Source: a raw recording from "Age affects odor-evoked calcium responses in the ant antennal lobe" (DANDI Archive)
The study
The authors image odour-evoked calcium signals in living clonal raider ants (Ooceraea biroi) about two weeks old (nurse-like) or two months old (forager-like), using five general odorants and two alarm pheromones at 3% or 48% in paraffin oil, plus the solvent.

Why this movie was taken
It is one of many trials collected to compare odour coding between ages, and was not chosen for what it shows. The ant is an 18-day-old clonal line B worker (ie1-DsRed, ObirOrco-QF2, 15xQUAS-GCaMP6s). GCaMP6s reports calcium in Orco-positive sensory axons in the glomeruli of the right antennal lobe; up is lateral, right anterior. 48% 4-methyl-3-heptanone (alarm pheromone) was triggered from 2.4 to 7.4 s; arrival at the antenna is not recorded. Top: mean of 4 planes 25-70 µm deep; bottom: mean of 4 planes 85-130 µm deep. Left: fluorescence, contrast set per row. Right: dF/F against the first 3 volumes (dark grey none, brighter a rise, black a fall). There are 40 volumes, 1.21 s apart, 0-47.18 s; 0.385 µm per pixel. Only 8 of 33 planes are used, so some glomeruli are missed. Planes are aligned in x and y only; depth shifts can cause mottling or flicker, and bleaching slow dimming.

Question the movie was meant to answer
Does calcium in the glomeruli change around this odour presentation, and if so where, when and for how long?

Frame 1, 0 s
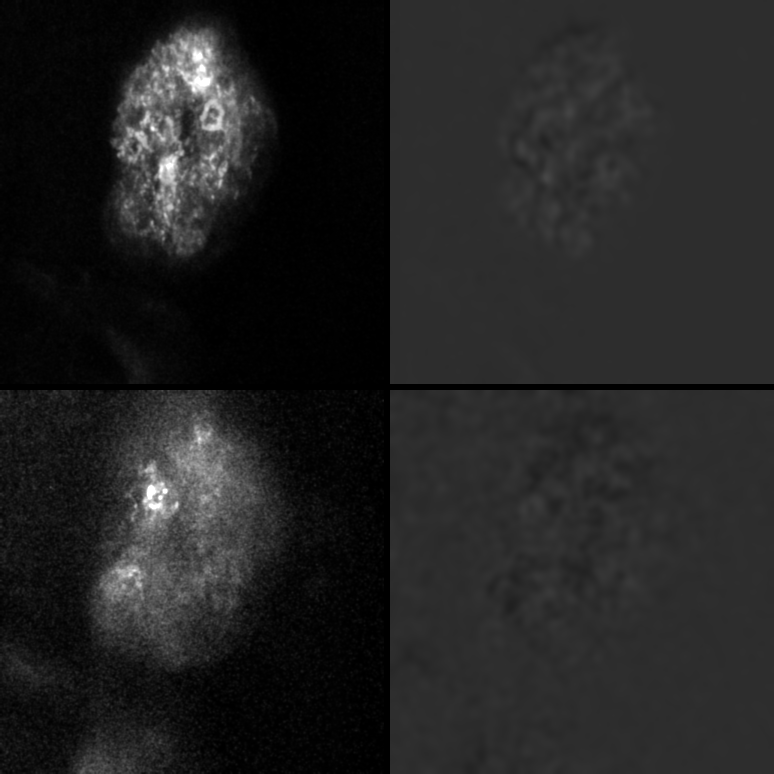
The right antennal lobe is at rest, before odour, with its Orco-positive sensory axons filled with GCaMP6s. These axons come from olfactory neurons in the antenna; in insects, those expressing the same odorant receptor generally converge on a shared glomerulus, where they synapse onto projection neurons and local interneurons. Orco is the co-receptor that forms the ion channel with each tuned receptor. Odour binding depolarises the neuron, spikes reach the terminals, and calcium entry there brightens GCaMP6s, so this is a readout of the lobe's input rather than its output.

In the shallow planes the axons form a dense mosaic, with several ring-like outlines where terminals probably line a glomerulus's rim around a core they fill less. Deeper, most of the lobe is a haze, probably from scattering, with bright terminals standing out mainly on its posterior side. Such resting brightness mixes axon density, reporter level and baseline calcium, so it does not mark active glomeruli.

The dF/F is almost flat, with only faint mottling and no glomerulus-shaped rise, though this volume helps define the baseline. The trial now asks whether the alarm pheromone 4-methyl-3-heptanone recruits a few glomeruli or many, and for how long.

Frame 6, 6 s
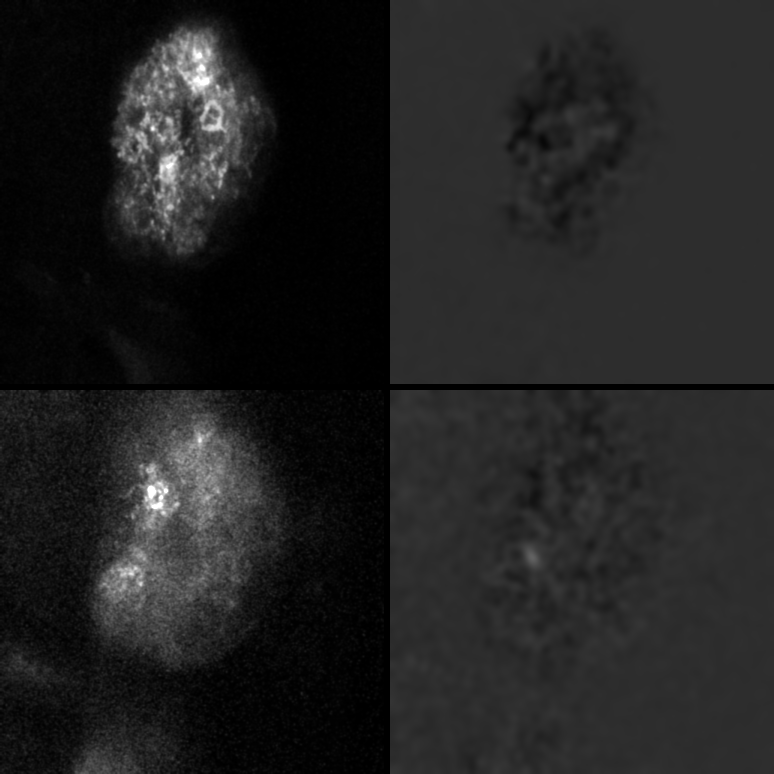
A small group of Orco-positive terminals in the deep planes may be starting to take up calcium. By 6 s, GCaMP6s has brightened by nearly 30% in one compact spot, about 6 µm across, at the anterolateral edge of the more medial of the two posterior bright clusters. The site is no different from its surroundings through 4 s and is already slightly raised at 5 s, by about 8%, which is hard to tell from the mottling in a single volume. The rise therefore probably begins about 2.5 s after the trigger and is clear by 3.6 s. Part of that delay is probably odour travelling to the antenna. If real, the spot suggests that neurons sharing one receptor are firing into one glomerulus while most imaged neighbours stay quiet; earlier work in this ant also found that alarm pheromones activate few glomeruli. A spot this small is only part of a glomerulus or a small one, and a depth shift is not yet excluded, so persistence is the test.

The shallow axons show no clear glomerular rise, only a patchy dimming. Similar mottling preceded the odour at 1 s, so bleaching or slight depth movement explains it more readily than inhibition of the terminals.

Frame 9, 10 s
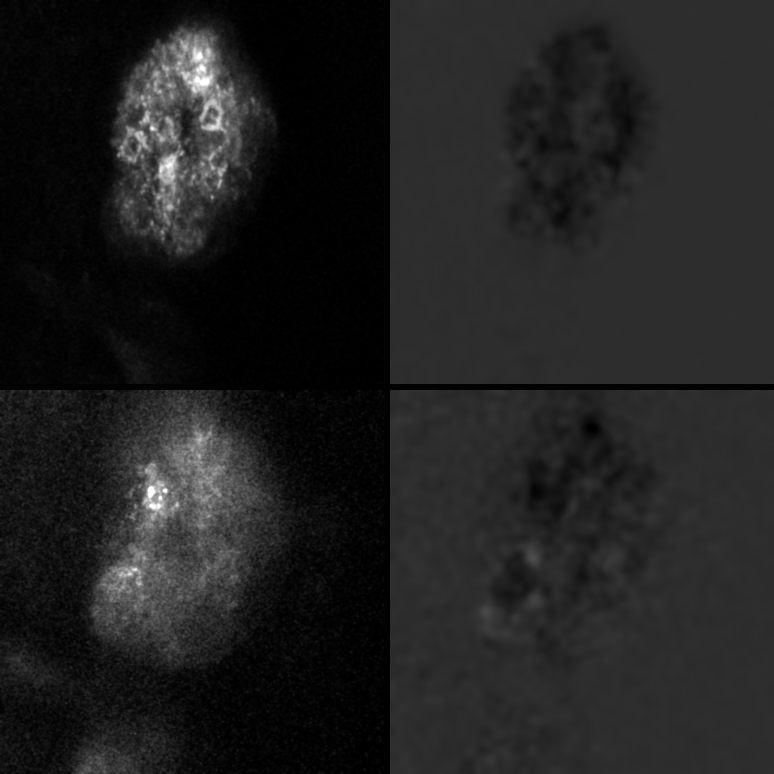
The terminals at the anterolateral edge of the medial posterior cluster kept their modest GCaMP6s rise through 7 and 8 s, so it was not single-volume flicker. It looks weaker by 8 s, just after the odour trigger ended at 7.4 s. That would fit neurons sharing one receptor firing less as pheromone clears, but the timing alone does not establish this.

By 10 s the lobe has probably moved in depth, which weakens the case for a calcium response. The cluster's terminals now look different at rest: several bright puncta in its core have faded and its rim is more distinct. The dF/F shows a dark core with a patchy brighter rim that includes the original spot. Shallow glomerular rims also look sharper, as if a different level were sampled. Deep dark patches were already growing at 8 s, so the shift may have begun then. The dimming is therefore poor evidence of inhibition, and no widespread recruitment of glomeruli is visible.

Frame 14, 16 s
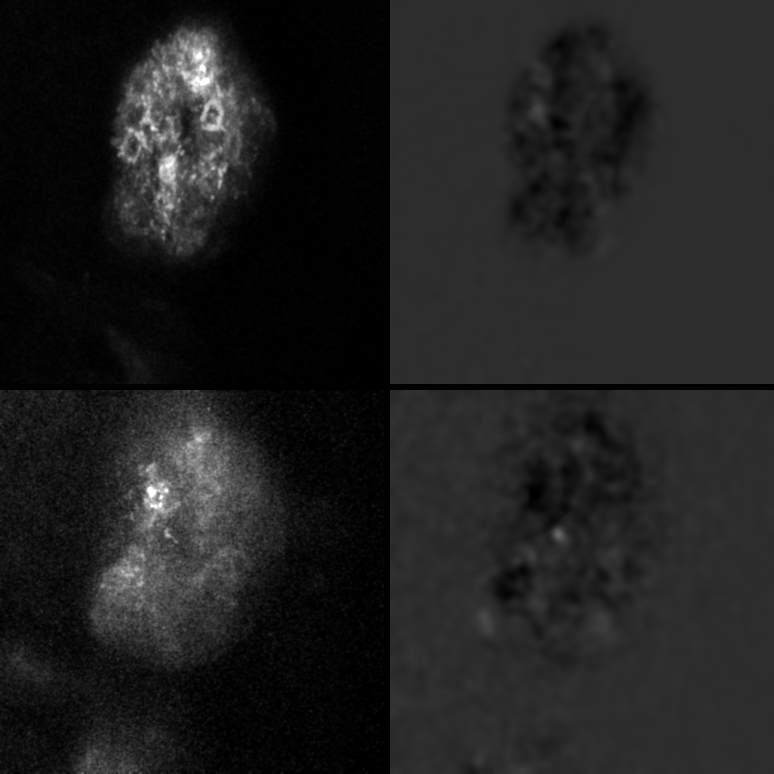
The deep terminals now show a new bright structure, a short stretch of neurite rather than a filled glomerulus. A calcium rise in one axon branch explains it at least as well as a branch entering the imaged depth. It is absent at 11 s, stands about 55% above baseline by 12 s, about 5 s after the trigger ended, and falls steadily to about 30% by 16 s. It lies between the two posterior clusters, slightly anterior to them, as a thin, curved process. The surrounding terminals keep their arrangement when it appears, which argues against a sudden depth jump, and a one-volume rise with slow decay is what GCaMP6s would show after a burst of spikes. The long delay and single branch fit spontaneous firing better than an odour response, since neurons sharing a receptor would be expected to light a broader patch of terminals.

In the shallow posterior axons, a small rise also steps up between 13 and 15 s, from just below baseline to about 7% above it, and holds at 16 s. One of the posterior ring outlines loses definition and nearby rims change shape, so a change in sampled depth probably contributes there. The earlier candidate at the edge of the medial cluster has faded to a trace, and the cluster's dark core persists. Fading fits pheromone clearing, but the movement prevents a firm reading. No broad glomerular recruitment is visible.

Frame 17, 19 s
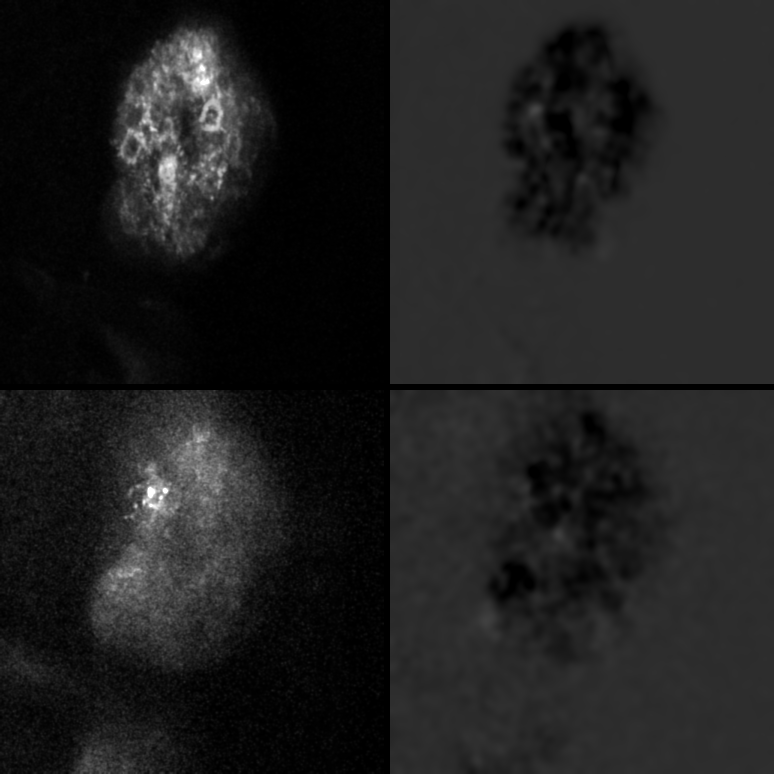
The lobe shows no new odour response about 12 s after the trigger ended; the axons seem instead to have moved to another depth. Between 18 and 19 s the dF/F darkens abruptly across much of the lobe in both depth ranges, by about 4-5% of baseline, too fast for ordinary bleaching. In the same step, fine puncta on the posterior side of the more lateral posterior cluster become distinct, and one shallow posterior ring becomes crisper. A change in which terminals are sampled explains both better than a drop in calcium, though lobe-wide suppression of the terminals cannot be fully excluded.

The thin process between the clusters weakens through 18 s and is nearly gone from the fluorescence at 19 s, leaving a faint dF/F trace. Its steady fading fits decaying calcium, while the extra loss in this step fits the branch moving toward the edge of the imaged depth. The original candidate at the medial cluster's edge declined to about 6% above baseline by 17-18 s and is lost in the same step, so the movement hides how long any response there really lasted.

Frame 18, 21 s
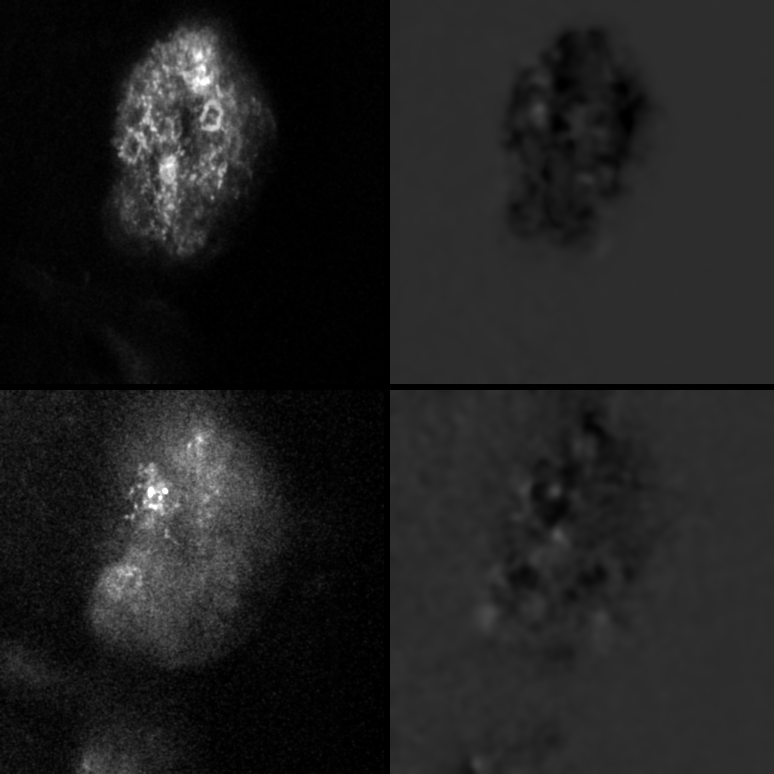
The lobe appears to be moving part of the way back toward its earlier depth, with no new odour response about 13 s after the trigger ended. The abrupt darkening at 19 s has largely reversed within one volume, most clearly in the deep planes. The medial posterior cluster again shows a rounded group of puncta and the crisp shallow posterior ring has blurred again, but the more lateral cluster keeps the fine outer puncta that became distinct at 19 s, so not everything has returned. Calcium recovering from inhibition would brighten terminals in place rather than rearrange them, so this weakens the lobe-wide suppression left open at 19 s.

The thin process between the clusters is faintly visible again, at about 15% above baseline, as expected of an axon branch near the edge of the imaged depth. The small dF/F rise at the lobe's posteromedial margin is not new: it has been present since 10 s and is only slightly stronger. A fainter patch farther anterior, lost at 19 s, has also come back. Both behave like displaced tissue rather than odour responses. The original candidate site shows no distinct rise.

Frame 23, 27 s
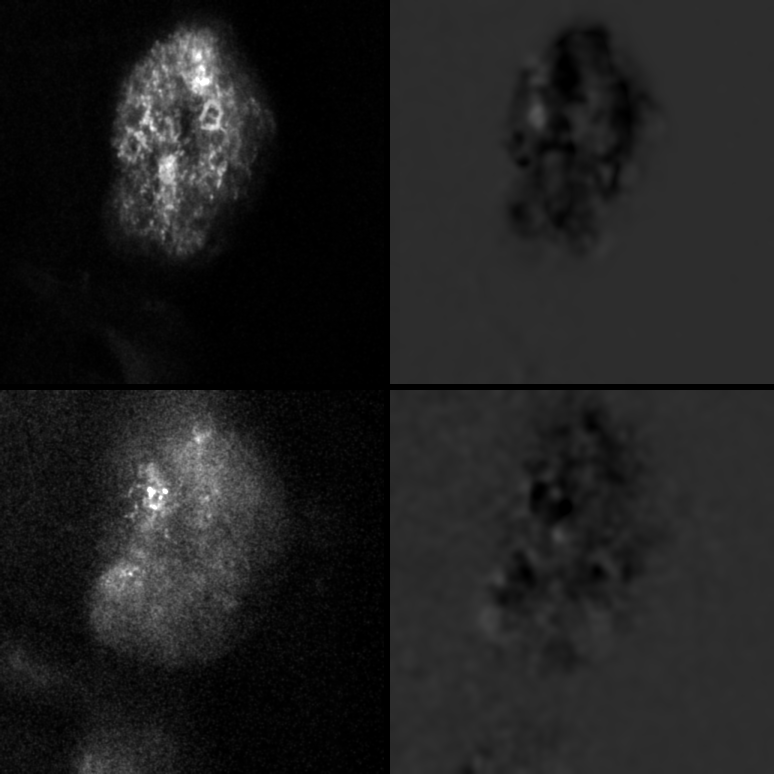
The antennal lobe shows no new odour response up to about 19 s after the trigger ended. It has not returned to its starting depth, so the recovery noted at 21 s was only partial. Deep dF/F keeps roughly the same pattern, with flicker between volumes. The core of the medial posterior cluster darkens further around 24 s and partly relaxes, while its rounded group of puncta gives way by 27 s to a few distinct points. That rearrangement fits small changes in which terminals are sampled better than inhibition; bleaching probably adds to the general dimming.

The rise at the thin process recovers slightly around 22 s and then fades again by 27 s, without spreading to fill a glomerulus. In the shallow posterior axons, the small rise that stepped up at about 15 s persists at roughly 10%, slightly stronger by 27 s. Ongoing calcium in those terminals is possible, but a sustained rise that starts more than 7 s after the trigger ended, beside darkened and reshaped neighbours, more likely reflects displacement. The original candidate site shows no renewed rise.

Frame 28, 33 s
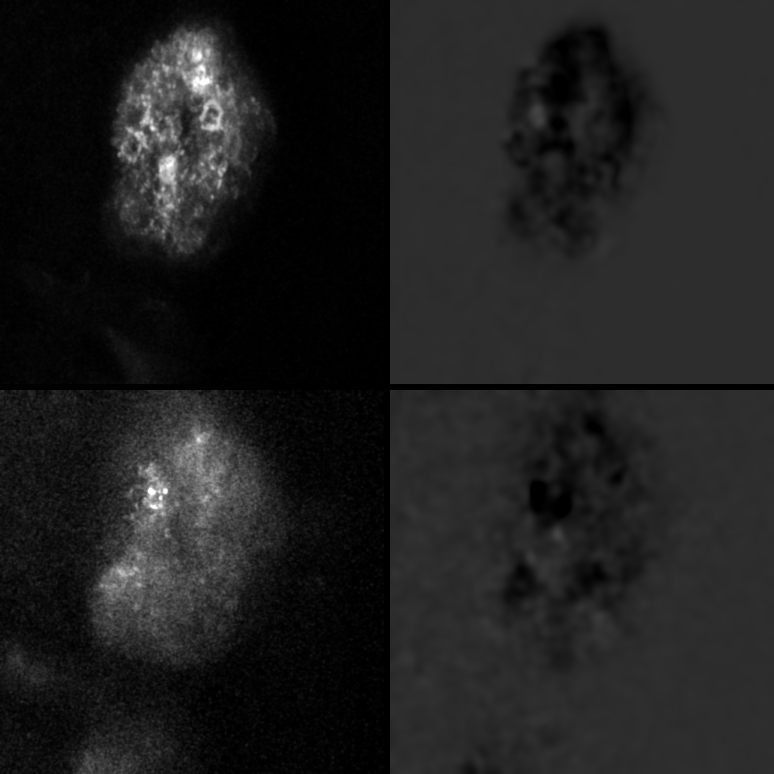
The lobe still shows no new odour response about 25 s after the trigger ended. Most axons hold their pattern, with the shallow rings recognisable throughout, so the imaged depth is fairly stable but not back at baseline.

The main change is in the more lateral posterior cluster, whose dF/F deficit deepens and fills in from about 30 s, while its brightest puncta stay nearly in place. That leaves less rearrangement to blame than at 19 s; bleaching on top of the earlier displacement is probably enough, but lower calcium in these terminals cannot be excluded. In the medial cluster the deficit instead eases around 30-31 s and partly returns by 33 s, and its remaining puncta blur, as small depth movements would produce.

The faint rise at the thin process persists without spreading. The small shallow posterior rise drops by about half at 30 s and stays there through 33 s, which argues against a growing late calcium response. The original candidate site shows no renewed rise.

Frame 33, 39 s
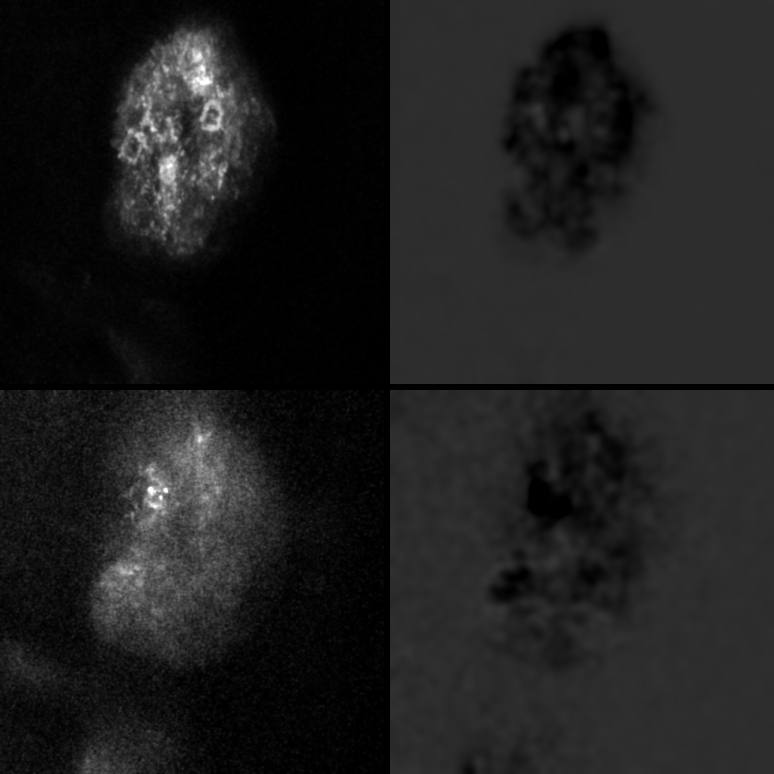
The lobe shows no new odour response about 32 s after the trigger ended, and the last small rises are disappearing. The shallow posterior rise weakens from 34 s and is essentially gone by 36 s. As it goes, a neighbouring posterior ring of terminals becomes crisper while the axons just lateral to it lose definition. Rim and neighbours changing together points to a different level being sampled, further weakening the case that this rise was late calcium activity.

The faint rise at the thin process also drops into its surroundings by 34 s, as expected if the axon branch has left the imaged depth or if its calcium has returned to rest.

The deep deficits persist. In the lateral posterior cluster the deficit changes shape around brighter puncta that hold their positions; in the medial one it is darker and more compact by 39 s. Bleaching on top of displacement probably explains this and the gradual shallow darkening, though slightly lower terminal calcium cannot be excluded. The original candidate site shows no renewed rise.

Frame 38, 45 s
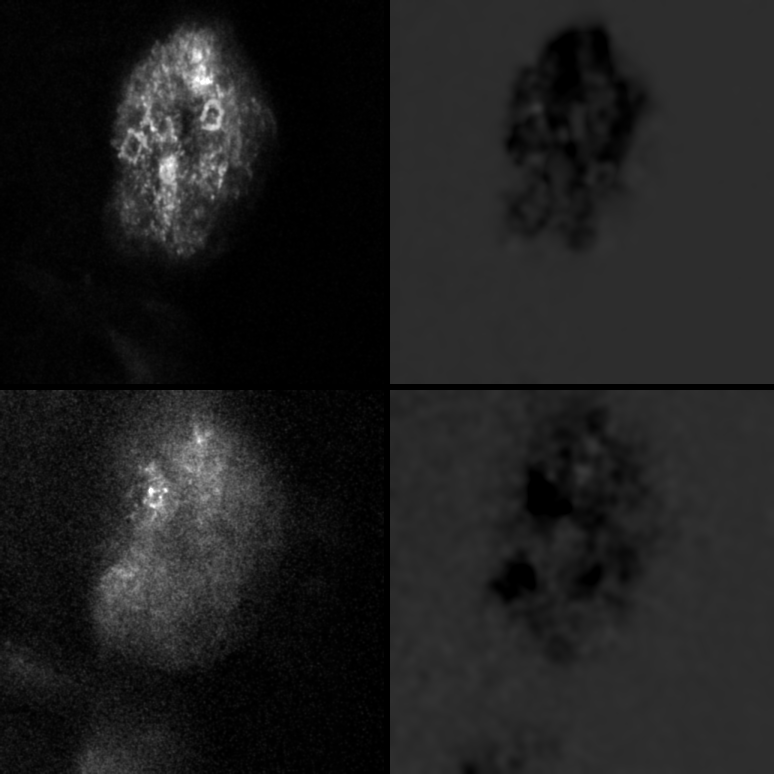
The lobe shows no new odour response about 38 s after the trigger ended, and its resting signal has nearly levelled off. The shallow rings and bright terminals stay in place, and shallow fluorescence holds at about 17% below baseline from 40 to 45 s. Most of that loss came earlier, fast at first and then slower, as bleaching on top of the earlier displacement would produce, although a small fall in resting calcium would look similar.

In the deep planes the medial posterior cluster keeps its deficit, slightly darker and fuller by 45 s, when the deep lobe as a whole also dips. A faint rise along its posterior rim at 40 s is gone by 41 s, too brief to count as renewed activity. A smaller deficit anterior to this cluster sharpens, blurs and sharpens again between 41 and 45 s, more like small depth shifts than inhibition switching on and off.

The medial cluster's early rise, clear from 6 s, therefore remains the only candidate timed to the odour in the imaged planes, and it is unconfirmed.

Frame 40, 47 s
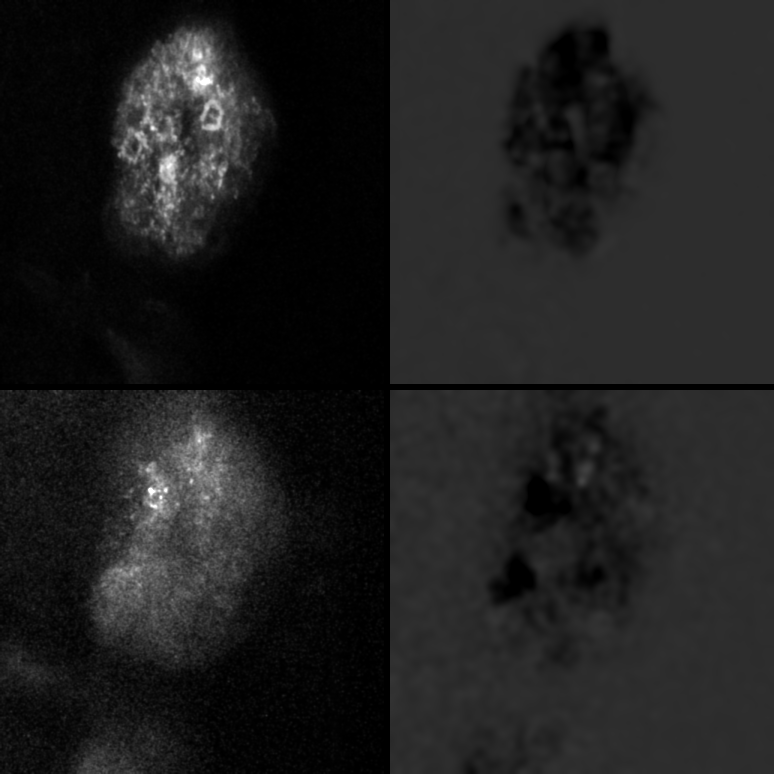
The lobe ends the trial with no convincing late odour response, about 40 s after the trigger ended. The deep terminals just anterolateral to the lateral posterior cluster do brighten slightly: a faint dF/F patch already present at 45 s strengthens to about 11% at 46 s, holds at 47 s and is joined by smaller spots nearby, while a new punctum appears close by in the fluorescence. Late calcium entry in a few axons is possible. However, the shallow axons change their dF/F pattern too, with a strip near the anterior ring losing some of its deficit and the posteromedial deficits rearranging, so a small depth shift is likelier. The deficit anterior to the medial cluster also breaks up at 46 s and partly re-forms at 47 s.

The two posterior clusters keep their deficits, leaving bleaching and displacement as the probable causes. Overall, this trial supports at most one weak input response timed to the odour, clear from 6 s and declining over the next 10 s or so, plus a possible isolated calcium event in one axon branch at 12 s. It shows no broad recruitment among the glomeruli imaged. Glomeruli in the unused planes could still have responded.

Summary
In this ant's antennal lobe, Orco-positive antennal neurons deliver odour information to glomeruli. GCaMP6s reports calcium in those incoming axons, so the movie shows lobe input, not projection-neuron output. At rest (0 s), shallow axons form a mosaic with ring-like glomerular outlines, and deep terminals are brightest in two posterior clusters.

After 4-methyl-3-heptanone was triggered (2.4-7.4 s), one compact spot, about 6 µm across, at the anterolateral edge of the medial posterior cluster brightened: faintly at 5 s, by nearly 30% at 6 s, falling to about half by 8 s and a trace by 16-18 s. Neurons sharing a receptor may have responded there. By 10 s the terminals had begun to rearrange, probably through depth movement. A thin process flashed up at 12 s without its neighbours rearranging and faded through 18 s, which could be calcium in one axon branch. A small shallow posterior rise stepped up at 15 s, halved at 30 s and was gone by 36 s. Widespread darkening at 19 s largely reversed at 21 s as puncta rearranged again. Shallow axons dimmed by about 17%, mostly before 35 s, while largely keeping their pattern, and both deep clusters developed lasting deficits, probably from bleaching plus displacement. A small anterolateral rise at 45-47 s came with other rearrangements.

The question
The movie answers the question only partly. No broad or strong glomerular calcium rise followed the odour in either depth range. The only candidate timed to the odour is the weak spot at the medial posterior cluster's edge, first hinted at about 2.4 s after the trigger, clear by 3.6 s, and declining until movement hides it at 19 s. Its duration is uncertain because depth movement overlaps its decay, and odour arrival is unknown. The process at 12 s may be a real calcium event but came about 5 s after the trigger ended. The other late rises and the falls are more easily explained by displacement or bleaching.

Other recordings sharpen this. In this same ant, ethylpyrazine raised deep signals by up to about 80% for many seconds, so the axons can report strong input, and it also raised the approximately matching site. A second recording of 4-methyl-3-heptanone in this ant showed no rise at that site, although its planes may differ in depth and it moved too. In another ant, the same pheromone lit a rounded, glomerulus-like area from about 5 s, which remained visible for over 30 s. The weak spot is therefore neither reproduced nor shown to be specific to the pheromone. Without solvent comparison a response is not established, and the 25 unused planes could contain responding glomeruli.

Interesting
1. Shallow axons outline several rings around dimmer cores, seen at 0 s and still at 47 s. Sensory terminals may occupy the glomerular rim, leaving the core to other neurites. I am confident of the rings, less so of this arrangement. Co-labelling sensory axons, projection neurons and synapses in fixed lobes would test it.

2. Deep posterior terminals form unusually bright puncta at rest (0 s). These could be large boutons, high reporter expression or high resting calcium. The puncta are clear, but their cause is unknown. A calcium-independent reporter in the same axons, plus electron microscopy, would separate these.

3. Both posterior clusters develop stronger deficits than most deep tissue (39 and 47 s). Bleaching and displacement are likeliest, since bright, compact terminals are sensitive to both, and the lateral cluster also darkens in this ant's ethylpyrazine recording, so its deficit is not particular to the pheromone. Reduced terminal calcium, for instance through presynaptic inhibition, is a weaker possibility. Solvent and no-odour trials with three-dimensional registration and a calcium-insensitive reference would test this, followed by GABA-receptor block if the deficit proved odour-dependent.

